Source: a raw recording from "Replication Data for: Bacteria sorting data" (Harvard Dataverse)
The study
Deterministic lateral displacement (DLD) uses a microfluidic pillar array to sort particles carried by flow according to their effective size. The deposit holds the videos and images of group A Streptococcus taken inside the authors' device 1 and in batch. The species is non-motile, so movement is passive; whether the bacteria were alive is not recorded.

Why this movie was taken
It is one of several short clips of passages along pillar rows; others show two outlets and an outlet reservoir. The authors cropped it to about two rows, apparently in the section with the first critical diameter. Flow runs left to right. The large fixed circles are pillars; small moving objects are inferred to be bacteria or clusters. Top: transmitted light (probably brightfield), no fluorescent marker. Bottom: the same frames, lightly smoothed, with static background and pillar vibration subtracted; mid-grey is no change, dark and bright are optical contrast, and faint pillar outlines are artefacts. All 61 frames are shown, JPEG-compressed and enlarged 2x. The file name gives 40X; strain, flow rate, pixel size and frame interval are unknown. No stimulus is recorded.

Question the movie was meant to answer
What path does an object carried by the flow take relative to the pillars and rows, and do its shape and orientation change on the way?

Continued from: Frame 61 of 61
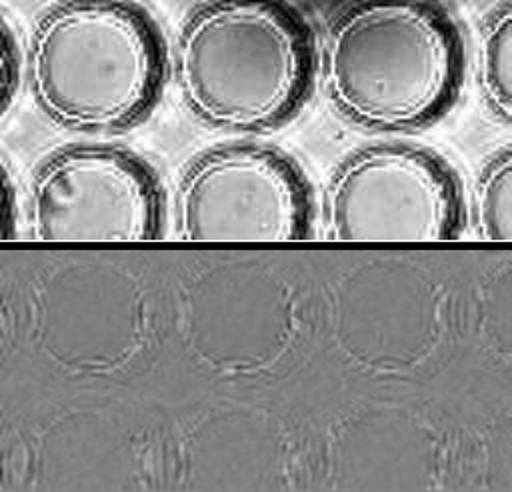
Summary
Group A Streptococcus cannot swim, so laminar flow carries its cells. Division habit sets its size here: unsplit daughters form pairs, chains or clumps, and effective size decides whether an object zigzags between rows or bumps along one. The frame interval is unknown, so times are frame numbers.

A fainter lane object, probably cells, passed first (frames 1–21). A compact object, probably a pair or small clump, entered at frame 5 and was followed until it left at about frame 58. It crossed three gaps (about frames 13–19, 28–34 and 43–48), speeding up from about a twentieth to a tenth of a pillar spacing per frame, then slowing in each pore. It rose on approaching each pillar and sank behind it, as expected where fluid parts and closes around a pillar. It passed three side openings (about frames 23, 37 and 52) without entering. Fainter objects also moved downstream, some still in view at frame 61.

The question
Partly answered. The compact object kept to one lane between the rows, passing on the same side of three lower pillars and heading the same way at the fourth (frames 5–58; see 17, 32 and 43). That fits bump mode, but a small object with a longer zigzag period would look the same, and contact with a pillar was never resolved. Its path was not exactly repeated: it crossed the second pore farther from the lower row than the first, then the third nearer again, by a few hundredths of a pillar spacing each time.

It showed no visible break-up. Streaks and bands in the gaps (frames 17, 30 and 45) mostly reversed, so they are probably optical; a larger clump in another clip of the study shows the same banding in its gaps. In the open pores the compact object was round, then oblique, then oval along the flow (frames 23, 38 and 54), which suggests a pair turned but does not prove it.

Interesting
1. The compact object's length-to-width ratio was about 1.1, 1.3 and 1.6 in successive pores, and its distance from the lower row changed as well. In other devices, making non-spherical particles rotate raises their hydrodynamic radius (PMC4785430), so turning might alter how hard each pillar pushes a pair. Confidence is moderate that both changes are real, low that one causes the other: an object in a neighbouring lane of another clip rises and falls in the same order of pores, so array unevenness or local flow may explain the shifts. High-speed, higher-resolution imaging of fluorescent singles, pairs and chains in one lane would test this.

2. Objects at different places in the lane moved at different paces. Two faint ones moved at about four-fifths of the compact object's open-pore pace (frames 26–35), one very faint spot at about a third (frames 37–50), while the first lane object, farther from the lower row, was faster (frames 13–20). Distance from the pillars and depth near the floor or roof could both matter, so depth could affect sorting. Confidence is moderate about the paces, low about the cause. Focal stacks or three-dimensional tracking would tell.

3. The speck and the material on the upstream pillar stayed fixed throughout, even as the compact object passed the speck (around frame 40). If bacterial, they could reflect surface adhesion that seeds clogging. Confidence is high that they are fixed, low that they are cells. DNA or cell-wall staining, and coated versus uncoated pillars, would test this.

